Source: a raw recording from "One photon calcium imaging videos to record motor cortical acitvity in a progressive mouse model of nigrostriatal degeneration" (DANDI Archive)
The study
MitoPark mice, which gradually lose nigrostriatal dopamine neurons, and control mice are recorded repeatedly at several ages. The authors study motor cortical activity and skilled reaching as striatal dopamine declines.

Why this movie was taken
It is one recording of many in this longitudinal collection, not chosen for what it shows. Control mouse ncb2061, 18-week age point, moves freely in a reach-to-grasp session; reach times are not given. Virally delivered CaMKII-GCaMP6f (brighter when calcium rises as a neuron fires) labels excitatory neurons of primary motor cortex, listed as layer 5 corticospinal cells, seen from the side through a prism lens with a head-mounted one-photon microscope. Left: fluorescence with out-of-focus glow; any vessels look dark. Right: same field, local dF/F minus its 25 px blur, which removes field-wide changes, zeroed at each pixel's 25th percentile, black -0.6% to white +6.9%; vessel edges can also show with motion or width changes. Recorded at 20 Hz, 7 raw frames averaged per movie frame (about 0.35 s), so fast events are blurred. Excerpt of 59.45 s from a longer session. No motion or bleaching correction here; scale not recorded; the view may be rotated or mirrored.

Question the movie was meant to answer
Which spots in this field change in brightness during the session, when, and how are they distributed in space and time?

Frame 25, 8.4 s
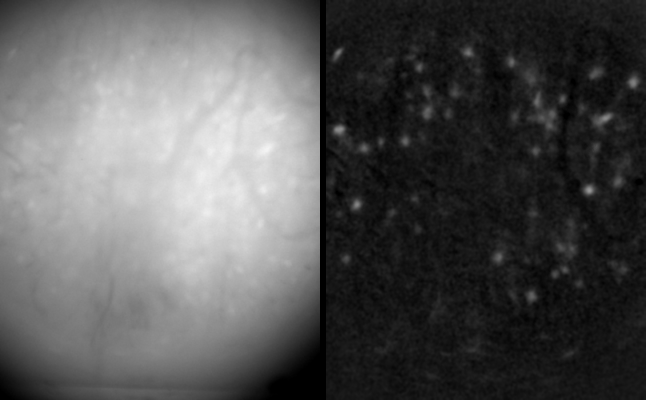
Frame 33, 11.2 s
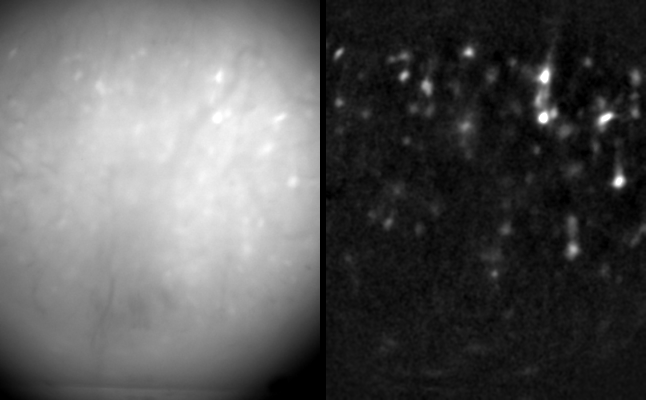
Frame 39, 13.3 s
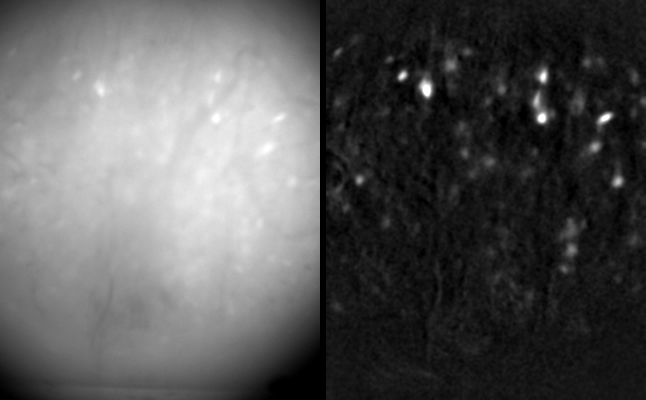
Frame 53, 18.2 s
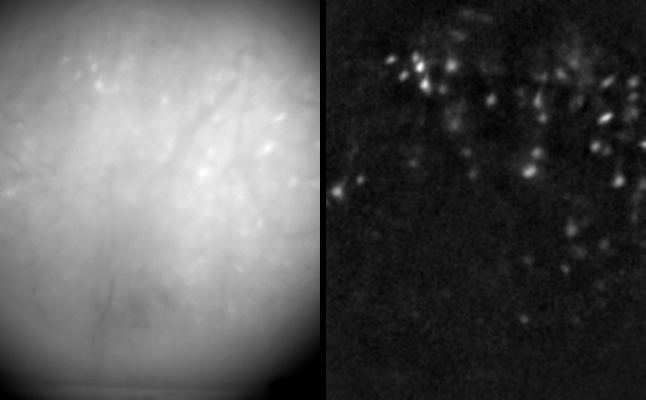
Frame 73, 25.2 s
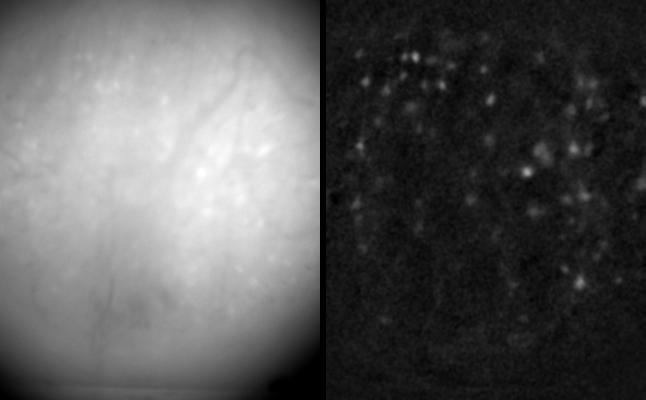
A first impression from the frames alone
A vessel-side source is bright mainly when the rest of the field is quiet and the vessel looks dark. Seen: this spot is among the brightest at 8.4 s, when overall activity is weak and a dark curve appears nearby. It seems to return at the same place at 52.5-54.2 s, just after the 50.7 s vessel darkening and during the deepest lull. It is faint or absent in the sheets showing the strong ensembles at 11-18 s and 31-40 s. Inference: it could be a neuron tuned to pauses or to the state change that starts the next ensemble. Alternatively, a shift in vessel width could unmask or refocus it, since it lies close to the vessel track. Two occurrences are suggestive only, and the notes report recurrence but not this inverse relation.

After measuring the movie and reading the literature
Sparse neuron beside vessel; quiet tuning unproven
One bright spot in a mouse's motor cortex does flash in two separate episodes as reported and looks like an ordinary firing nerve cell rather than a blood-vessel effect, but three flashes in one minute are too few to tell whether it prefers quiet moments.

First, what is missing. The claim needs reach or movement times and the full session; neither is available. The evidence is 3 events of 1 source in one 59 s clip, about 5% of the raw session, so the claimed inverse relation could be a product of the excerpt.

The reader saw a spot beside a curved vessel bright at 8.4 s and near 53 s, and suggested either a cell tuned to pauses or a vessel unmasking it. The spot is real. It fires at frames 23-30, 151-158 and 162-164, at a centroid fixed within 0.15 px, and has no event during the 31-45 s ensembles, also when measured only against its own surround. The rise takes a few movie frames and the half-decay 1-2 s, as a labelled neuron should look. Averaging seven raw frames blurs brief firing but cannot create these events; there is no projection.

The vessel account fails. The nearer track is darkest at frames 144-147, while the cell is silent, and has recovered when the cell peaks. Darkening at frames 69-70 and 125-127 brings no event. It is mildly dark at both episode onsets, which favours the idea, but the best lagged correlations (0.39 and 0.32) lie within time-shifted controls (p=0.12 and 0.59), and the vessel signal is a tenth as large. The same track darkens when the field is quiet (r=-0.41), so quiet, vessel and source can coincide without a causal link.

Quiet preference is unresolved. Against it, event 1 came with 15-21 other sources active, around the median of 19, and the whole-trace correlation of about -0.29 has p about 0.08. For it, event 2 starts at the deepest lull, a stricter activity threshold makes the onset of event 1 quiet too, and mean activity at the three onsets is low (p=0.018), although one frame earlier it is not (p=0.11). These tests are uncorrected and the source was selected by eye. It is not exceptional: 20 of 192 sources are more negative, and comparable sources occur in 3 of 3 other control movies (4-12%). Nominally significant quiet-biased sources exceed 5% in all four movies, which supports heterogeneity of tuning in these fields but not this cell in particular.

The nearest paper opened, the source study PMC13252005, already reports CSp cells correlated negatively with movement. A confirmed quiet preference here would probably be another such cell. The seen part is a transient source with the stated timing; its tuning, cell type and cause are untested. I hold an ordinary sparse neuron as most likely (78%).

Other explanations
1. Quiet-preferring or movement-down-modulated neuron: about 19%. For: onset test p=0.018, strongest event in deepest lull, quiet-biased sources exceed 5% in all four movies (16/192, 31/190, 35/238, 23/158 at p<0.05; binomial p=0.03 to below 1e-5, but sources are not independent). Against: event 1 at median activity by the main count, whole-trace p about 0.08, frame-before-onset p=0.11. Decisive tests, aligning with reach and movement times and using the full session, cannot be run here.
2. Vessel width change unmasks or refocuses the spot: about 2%. For: the nearer track is mildly dark at both onsets (0.20-0.25 at frames 23-24, 0.23 at frame 151). Against: it is darkest at frames 144-147 (0.28-0.38) with the source silent, back to 0.03 at the peak, and 0.15-0.19 at frames 69-70 and 125-127 without events; source change is over 10 times larger. This track is itself darker when the field is quiet (r=-0.41), which may be why the reader saw them together.
3. Processing or motion artefact: about 1%. Against: ring-subtracted trace and fixed centroid.
4. A cell marking the start of the next ensemble is part of rival 1; counts in the five frames after onset rise only after event 2.

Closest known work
PMC13252005 (opened, keyword passages; nearest): same dataset, reports down-modulated M1 and CSp cells at grasp onset. Same: some cells are less active around movement. Differs: aligned to grasps, not to population lulls. Nothing established is left as new; only the untested possibility of lull timing outside reaches.
PMC12095750 (opened, keyword passages): M1 corticothalamic cells are suppressed during movement, corticospinal cells correlate positively. Differs: identified cell type and measured behaviour.
PMC10175564, PMC9620742 (not opened, abstracts): heterogeneous corticospinal or PT movement signals.
PMC12119086 (not opened, abstract): haemodynamic occlusion contaminates fluorescence; relevant to the vessel rival.

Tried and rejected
A second nearby spot (x199, y219), bright at 54.2 s, fires through frames 80-113 in the busy period and is silent at 8.4 s, so it is not the recurring source. Wide-blur subtraction hiding busy-period events: rejected by the soma-ring trace. Lagged vessel coupling: within time-shifted controls. Excess of sources silent in the busiest third: 22 observed against 26-45 expected under independent shifts, so no excess here, although this null ignores that sources make up the count.

